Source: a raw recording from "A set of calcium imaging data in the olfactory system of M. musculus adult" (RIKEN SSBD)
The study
In vivo two-photon GCaMP imaging of sensory neuron cell bodies, their axon terminals in glomeruli, and mitral/tufted cells. The collection compares activity during nasal airflow (natural breathing, artificial sniffing or continuous flow) and during odors at several dilutions.

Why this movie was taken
It is one odor trial of a series, in a living, tracheotomized mouse. The olfactory bulb is filmed with GCaMP3 (brighter when calcium rises), inferred to be in mitral/tufted cell dendrites in glomeruli. Odor: ethyl hexanoate, 1:100 (from the file name). Artificial sniffing, one cycle per 0.6 s, is inferred. Stimulus times are not recorded; onset near 55 s is inferred from sampled trials of this series, and the offset is not given. Both panels show the same 509 x 509 µm field (1.99 µm per pixel). Left: fluorescence in gray. Right: dF/F against the mean of 48-53 s; black no change, red to yellow to white increase, blue to cyan decrease. 88 frames, 0.429 s apart, cover 39.9-77.3 s of an 81 s recording. Frames are 3-frame running means, without motion or bleaching correction; detector offset is not subtracted. Single sniffs cannot be resolved, and fast flicker or banding may be aliasing.

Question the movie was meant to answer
Does fluorescence change around the inferred odor time, and if so where, in which direction and for how long?

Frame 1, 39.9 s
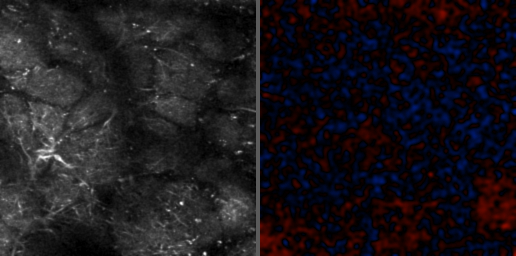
The olfactory bulb is at rest before the odor, its glomeruli showing only weak activity differences. Each glomerulus is a ball of neuropil where, as known from other work, axons of sensory neurons expressing one odorant receptor release glutamate onto the apical dendrites of mitral and tufted cells. Here those dendrites, the inferred site of GCaMP3, fill rounded or elongated territories, roughly 75-130 µm long and 40-100 µm wide, in line with the 78 µm median effective diameter of mouse glomeruli (PMC12686850). Darker gaps between them probably hold unlabelled juxtaglomerular cells and vessels. One thick, branching process, probably a dendritic trunk dividing into its tuft, stands out among them; its brightness may reflect indicator content as much as calcium.

Odorant binding in the nose should depolarize sensory neurons, and their glutamate should raise dendritic calcium, while periglomerular and other inhibitory interneurons can suppress some outputs. Ethyl hexanoate therefore tests which glomeruli are excited, suppressed or left alone. Airflow alone can also drive sensory neurons mechanically, so this resting state may include sniff-driven activity.

For now most of the field shows only a fine mixture of small rises and falls, mostly noise. A glomerulus near the lower right edge and parts of the lower field sit coherently but slightly above their 48-53 s reference, which could be fluctuating ongoing activity, bleaching or slight tissue movement.

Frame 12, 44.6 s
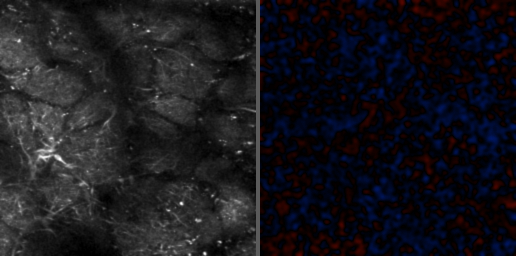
The bulb stays in its ongoing, pre-odor state, with no lasting calcium change in any glomerulus. The glomerulus near the lower right edge does not hold its small elevation: its dendrites fall to near reference within about a second, rise weakly again, by about 5%, around 41.2 s and 42.9 s, then settle back by 43.8-44.6 s. Part of the large neighbouring glomerulus rises with it at times, notably at 42.9 s.

This coming and going argues against steady bleaching as the main cause. It would fit mitral/tufted dendrites following airflow-driven input from sensory neurons, which in other work contributes to glomerulus-specific resting activity (PMC13116878). The tempo cannot be trusted: a 0.6 s sniff sampled every 0.429 s would alias to about 1.5 s, although averaging three frames should leave only about a fifth of such a false rhythm, and smoothed noise also wanders over one to two seconds. Breathing- or pulse-related tissue movement remains possible. Any odor response must outlast and exceed these fluctuations.

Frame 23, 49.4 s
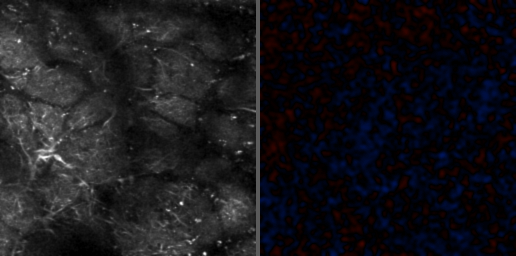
One glomerulus produces a brief calcium rise before the inferred odor time. The dendrites of the compact, brightly labelled glomerulus right of centre brighten together at 46.3 s, more strongly at 46.8 s, and are back near reference by 47.6 s. The rise fills most of this glomerulus and largely spares its neighbours, which favours calcium entry over tissue movement. The three-frame averaging blurs its true duration.

This is probably a spontaneous or airflow-evoked burst shared by the glomerulus's mitral and tufted cells. In other work, external tufted cell bursting, gap junctions and glutamate released from dendrites synchronize such sister cells. A weaker patch near the upper right rises at the same time, while part of the large lower glomerulus dips; lateral inhibition could cause that dip, but it is too faint to claim.

By 48.5-49.4 s the field is quiet, partly by construction because these frames lie within the reference window. A brief rise in one glomerulus therefore cannot by itself indicate odor.

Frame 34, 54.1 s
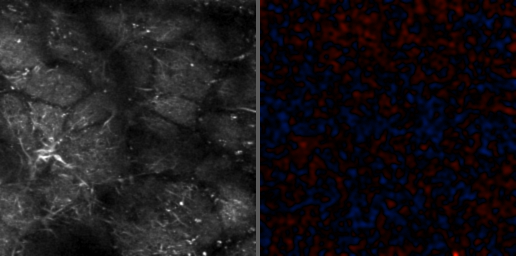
The bulb is still in its ongoing state, and no glomerulus shows a lasting calcium change just before the inferred odor time. The dendrites of the glomerulus near the lower right edge rise together again at 51.9 s, with a fainter rise across part of the large neighbour, and are much weaker by 52.4 s. Its repeated rises suggest that this glomerulus receives more airflow-driven input or has more excitable tufted cells than most, although local tissue movement could also recur there.

At 52.4 s a weak, diffuse rise covers the dim neuropil below the compact glomerulus and reaches partly into it, then is gone by 53.2 s. It ignores clear glomerular borders, so it could come from out-of-focus dendrites or a slight focus shift as easily as from local calcium entry.

The faint elevation along the upper field at 54.1 s is no larger than earlier fluctuations and cannot yet be called an odor response.

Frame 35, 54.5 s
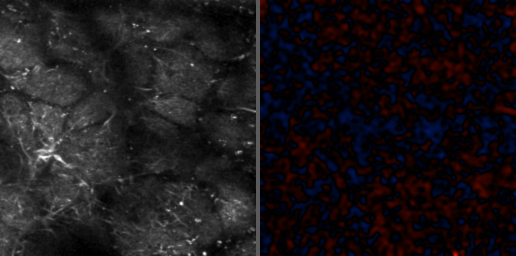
The bulb shows no clear odor response yet, half a second before the inferred onset. The mitral/tufted dendrites of the large lower glomerulus and its lower-right neighbour drift slightly above reference together, while the dim neuropil just below the compact glomerulus sits slightly under it. Both shifts are as small and patchy as the earlier fluctuations, and this pair of glomeruli has risen together before, so shared airflow-driven input, or tissue movement common to both, remains the simplest explanation.

The elevation along the upper field has already thinned and become patchier, which supports treating it as a fluctuation. The faint dip could be the first sign of inhibition by periglomerular cells, but a small focus shift would look the same in such dim tissue. Because each frame averages three, an odor-driven calcium rise would first appear weak and blurred; only continued growth within glomerular borders would separate it from this background.

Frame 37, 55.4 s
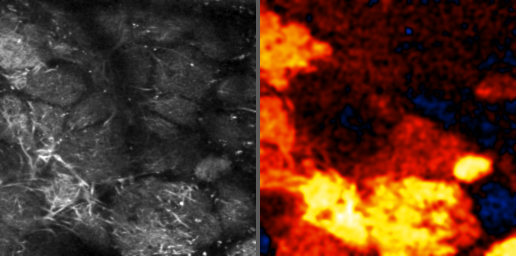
The odor response has begun: mitral/tufted dendrites in a subset of glomeruli take up calcium strongly, while their neighbours stay near reference. The large lower glomerulus, the fibrous one beside it, a small, previously dim one to its upper right and one at the lower right corner rise first, at 54.9 s, and intensify by 55.4 s. Glomeruli at the upper left and left edge join only at 55.4 s. Stronger or faster receptor input probably recruits the first group; averaging blurs exact onsets, but not this order.

Glomerular borders and the fixed position of fine dendrites argue against movement. The weaker rise in the dim neuropil above the large glomerulus could be local or out-of-focus signal, and it gives no support to reading the earlier dip there as inhibition.

The restless lower-right glomerulus now falls below reference as its large neighbour rises, so the two do not simply share input. Periglomerular inhibition or lost ongoing drive could explain this, if it lasts.

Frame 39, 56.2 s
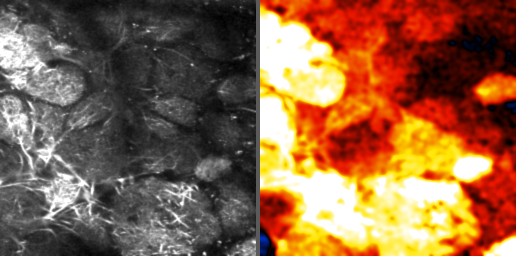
The odor response is spreading to more glomeruli, and those that joined later are now climbing fastest. The upper-left and left-edge glomeruli brighten steeply. Just below the upper-left one, an oval glomerulus that was near reference at 55.4 s joins by 55.8 s and fills to its sharp border by 56.2 s. The large lower glomerulus still climbs to 55.8 s, from roughly +70% to over +100%, and only then begins to level off. This staggering probably reflects receptors of differing affinity being recruited as odorant accumulates over sniffs, or slower drive through external tufted cells.

The dim neuropil above the large glomerulus now has a clear angular border, so its rise is probably local rather than mostly out of focus. The lower-right glomerulus stays below reference until 55.8 s, then rises weakly, so its dip was brief; early inhibition overtaken by excitation would fit, as would a lapse in ongoing drive. Weak rises in the gaps could come from fine dendrites or out-of-focus light. Much of the upper-right glomerulus remains near reference, so the response is broad but still selective.

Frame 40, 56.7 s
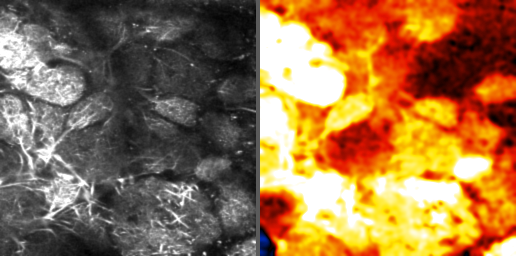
A second wave of glomeruli now joins the odor response, a little over a second after the first group. Mitral/tufted dendrites of the compact glomerulus right of centre, the fibrous one left of centre, one at the upper edge and a dim one below and to the right of the compact glomerulus all rise sharply within about half a second. The restless lower-right glomerulus also climbs further, so its early dip has given way to excitation.

The compact glomerulus burst on its own before the odor, so its lateness is unlikely to reflect poor excitability. Weaker receptor input that builds over sniffs, or early inhibition being overcome, is more likely. A lower rim separates it from the neuropil below, which supports local calcium entry.

Early responders already diverge. The oval glomerulus still gains and the angular neuropil levels off, while the left part of the large lower glomerulus and the fibrous one beside it are past their peaks, and the small right-edge one begins to slip. Their drive, or their response to it, is therefore already weakening while other glomeruli are still being recruited. The large upper-right glomerulus remains near reference, and the lower-left corner stays below it, possibly suppressed.

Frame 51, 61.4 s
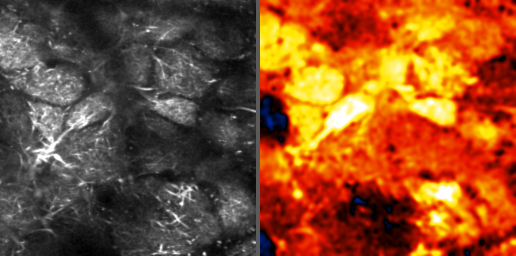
The glomeruli are now moving in opposite directions: several early responders lose their calcium while a third group is still gaining it. The left-edge glomerulus collapses within about two seconds and its core goes slightly below reference by 59.7 s. The left part of the large lower glomerulus and its fibrous neighbour fade almost as fast, and the small right-edge one more slowly, still about 30% up at 61.4 s. The upper-left group declines more slowly and stays elevated.

The second-wave compact and left-of-centre glomeruli peak around 57.5-58.8 s and then ease. The large upper-right glomerulus, near reference until 56.7 s, climbs gradually as its fine dendrites light up through 59.7-61.4 s, along with its dim left neighbour, which began earlier.

Most of the large lower glomerulus drops close to reference, yet its fibrous upper-right part stays high, so what I called one glomerulus is probably two.

The fast decay suggests sensory neurons adapting or entering depolarization block, or inhibition from interneurons. Elsewhere, glutamate input itself often adapts at higher concentrations (PMC8059884), and growing inhibition can curb sensitive glomeruli (PMC11908152). Odor offset could contribute to the falls, and the late rise could be slow recruitment or release from inhibition.

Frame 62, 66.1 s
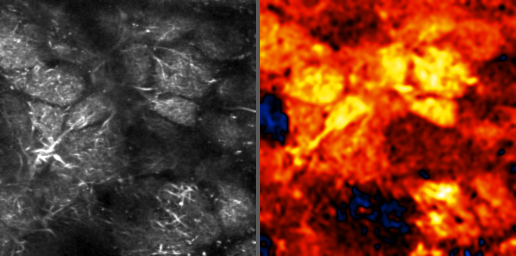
The odor response is now winding down unevenly: most excited glomeruli lose calcium gradually, while the large upper-right one holds its late rise. The left-of-centre and compact glomeruli ease steadily, the upper-left corner and the oval glomerulus beside it each lose about a third of their signal, and the dim glomerulus below and to the right of the compact one drops from about 60% to 35% above reference. The angular neuropil falls as a unit to within about 15% of reference, further support for a separate local response. The left-edge glomerulus remains slightly below reference, and the left part of the large lower one settles at it with only scattered small dips.

The left-edge glomerulus emptied within about two seconds earlier, so indicator kinetics cannot explain these slow declines. They probably reflect continuing but weakening input: receptor adaptation, slow odorant clearance or growing inhibition. No shared abrupt drop marks odor offset. The upper-right glomerulus's persistence argues against bleaching and could reflect less-adapting receptors or prolonged tufted-cell drive.

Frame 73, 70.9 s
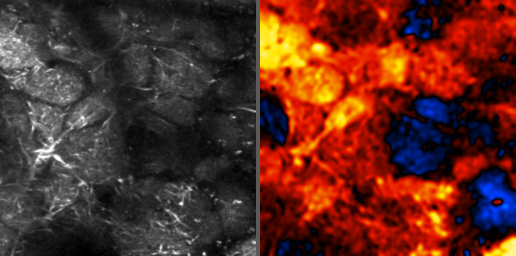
The odor response breaks up abruptly, and a brief shared rise comes first. At 67.4-67.8 s several excited glomeruli regain calcium together: the compact one climbs from about 70% to 93% above reference and its dim lower-right neighbour from 30% to 50%. They then fall almost together between 67.8 and 70.0 s, probably because odor drive ended; the same sequence at the same time in two repeat trials points to a stimulus or airflow change. The compact glomerulus falls below reference by 69.6 s; the angular neuropil and the restless lower-right glomerulus cross it by 68.7 s and an upper-edge patch follows, while the upper-right glomerulus only drops to weak elevation.

The undershoots, up to about 20%, probably mean that ongoing or airflow-driven activity is suppressed, through adapted receptors or inhibition outlasting excitation. One small process in the lower-right glomerulus stays bright.

Others move the opposite way: the left part of the large lower glomerulus and the lower-left corner, below reference until now, rise from about 67 s, the lower-right corner by 68.7 s, the upper-left corner from 69.1 s and the lower-left fibrous glomerulus from 70.0 s. Rebound or disinhibition would fit, as some mitral/tufted cells respond to falling odor concentration (PMC6397952). Such opposite changes within glomerular borders argue against a focus shift. The oval and left-of-centre glomeruli stay elevated, so recovery is glomerulus-specific.

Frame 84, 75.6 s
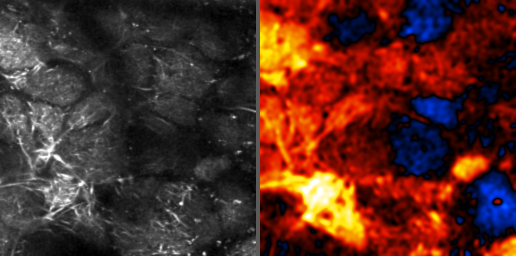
A second, late wave of calcium entry follows the inferred end of odor drive. Mitral/tufted dendrites of a fibrous glomerulus in the lower left, already recovering at 70.9 s, strengthen from about 35% to nearly 110% above reference and plateau by 73.9 s. Processes running from it to the left edge light up as well, and its lower-right neighbour follows more slowly, reaching about 65% by 75.6 s. The lit processes are probably tufted-cell dendrites carrying strong firing beyond the glomerulus.

The left-edge glomerulus climbs above reference by 72.1 s and keeps rising, and the small right-edge one brightens steadily from 70.9 s. The returning glomeruli had lost their early responses quickly, which fits receptor neurons recovering from depolarization block as odorant clears. Release from inhibition or network bursting could do the same, and mitral/tufted signals cannot choose between them. The upper-left and lower-right corners, which recovered first, are already fading.

The oval, left-of-centre and upper-right glomeruli keep fading, while the compact, angular and restless lower-right ones stay below reference, joined by patches along the upper edge. Suppression has lasted over five seconds in the first three, so recovery is not one network-wide process.

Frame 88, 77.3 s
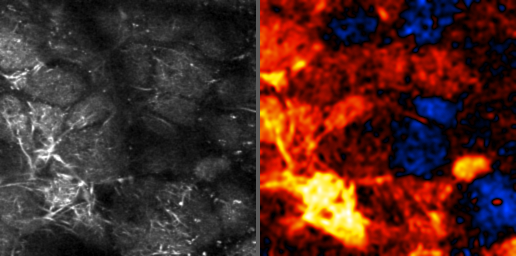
The late wave of calcium entry is still moving between glomeruli: it fades in some while others gain. The upper-left corner loses half of its remaining calcium within about two seconds, while small spots along its lower border stay high, probably dendrites of a few cells still firing. The lower-left fibrous glomerulus eases slightly from its peak and its processes toward the left edge dim, but its lower-right neighbour climbs from about 65% to 85% above reference, and the two remain the strongest. The left-edge glomerulus gains further by 76.4 s, along with a trunk leaving it, then slips; the small right-edge one holds.

The left-of-centre glomerulus has stopped fading and its tapering trunk stays lit, as expected if calcium fills connected dendrites. The oval glomerulus continues toward reference and the upper-right one barely changes. The compact and angular ones remain suppressed, as does the restless lower-right one, though slightly less.

The bulb thus has not recovered when the movie ends, about nine seconds after the shared fall began. Lingering odorant, receptor recovery and circuit inhibition probably all contribute, but mitral/tufted signals alone cannot separate them.

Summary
Sensory neurons expressing the same odorant receptor converge on a glomerulus and excite mitral and tufted dendrites, while local interneurons can restrain them. GCaMP3, inferred to be in those dendrites, reports the resulting calcium. Before odor, activity fluctuated weakly, with one brief burst in the compact glomerulus at 46.3-47.2 s. From 54.9 s, lower and right-edge glomeruli took up calcium, followed by the upper-left and left-edge ones at 55.4-56.2 s and the compact and left-of-centre ones near 56.2-56.7 s. The left-edge glomerulus then collapsed within about two seconds and the small right-edge one over several, while the upper-right one rose until about 63 s and held. Several glomeruli rose briefly at 67.4-67.8 s, then dropped together by 70.0 s, probably as odor drive ended. The compact, angular and restless lower-right ones fell below reference, while the lower-left fibrous, left-edge and small right-edge ones rose again from about 70-72 s. Receptor adaptation, odorant clearance and inhibition probably shaped these differences. The field had not recovered by 77.3 s.

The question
The movie answers clearly whether and where fluorescence changes, but only partly for how long. At 54.1 s the field is near reference; by 56.2 s many glomeruli are strongly elevated while much of the upper-right one is not. Increases dominate, but direction varies with place and time: at 66.1 s the left-edge glomerulus is slightly below reference while the upper-right one is high, and at 77.3 s the compact, angular and restless lower-right ones are 5-15% below it. Responses last from two to three seconds to beyond the movie's end. Two repeat trials show the same order, collapse near 68 s and late return, so these phases are tied to the stimulus. Without a recorded offset or an odor-free trial, odor-driven, after-odor and airflow effects cannot be fully separated.

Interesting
1. The lower-left fibrous, left-edge and small right-edge glomeruli responded early, lost their calcium, then brightened again after 70-72 s. Their sensory neurons may enter depolarization block and recover as odorant clears; inhibition that grows with excitation, as in PMC11908152, could also do it. Across the three trials, in file order, the late return grows while the early response does not, so odor history may matter. The pattern is clear, the cause uncertain. Test by imaging sensory terminals and dendrites together: block predicts a gap in both that vanishes at low concentration, inhibition of the dendrites a gap in dendrites alone.

2. The compact, angular and restless lower-right glomeruli stayed below reference for over seven seconds, and did so in all three trials. Adapted receptors may no longer pass on airflow-driven input, or inhibition may outlast odor; in other work mitral/tufted suppression mostly accompanies reduced glutamate input (PMC8059884). I am fairly sure of the suppression, not its source. Test by stopping airflow, and by blocking GABA receptors while imaging terminals and dendrites.

3. The upper-right part of the large lower glomerulus stayed high at 66.1 s while its left part had returned to reference. Two adjoining glomeruli are more likely than compartments within one, with moderate confidence. Test by mapping receptor-specific axons and imaging in depth.

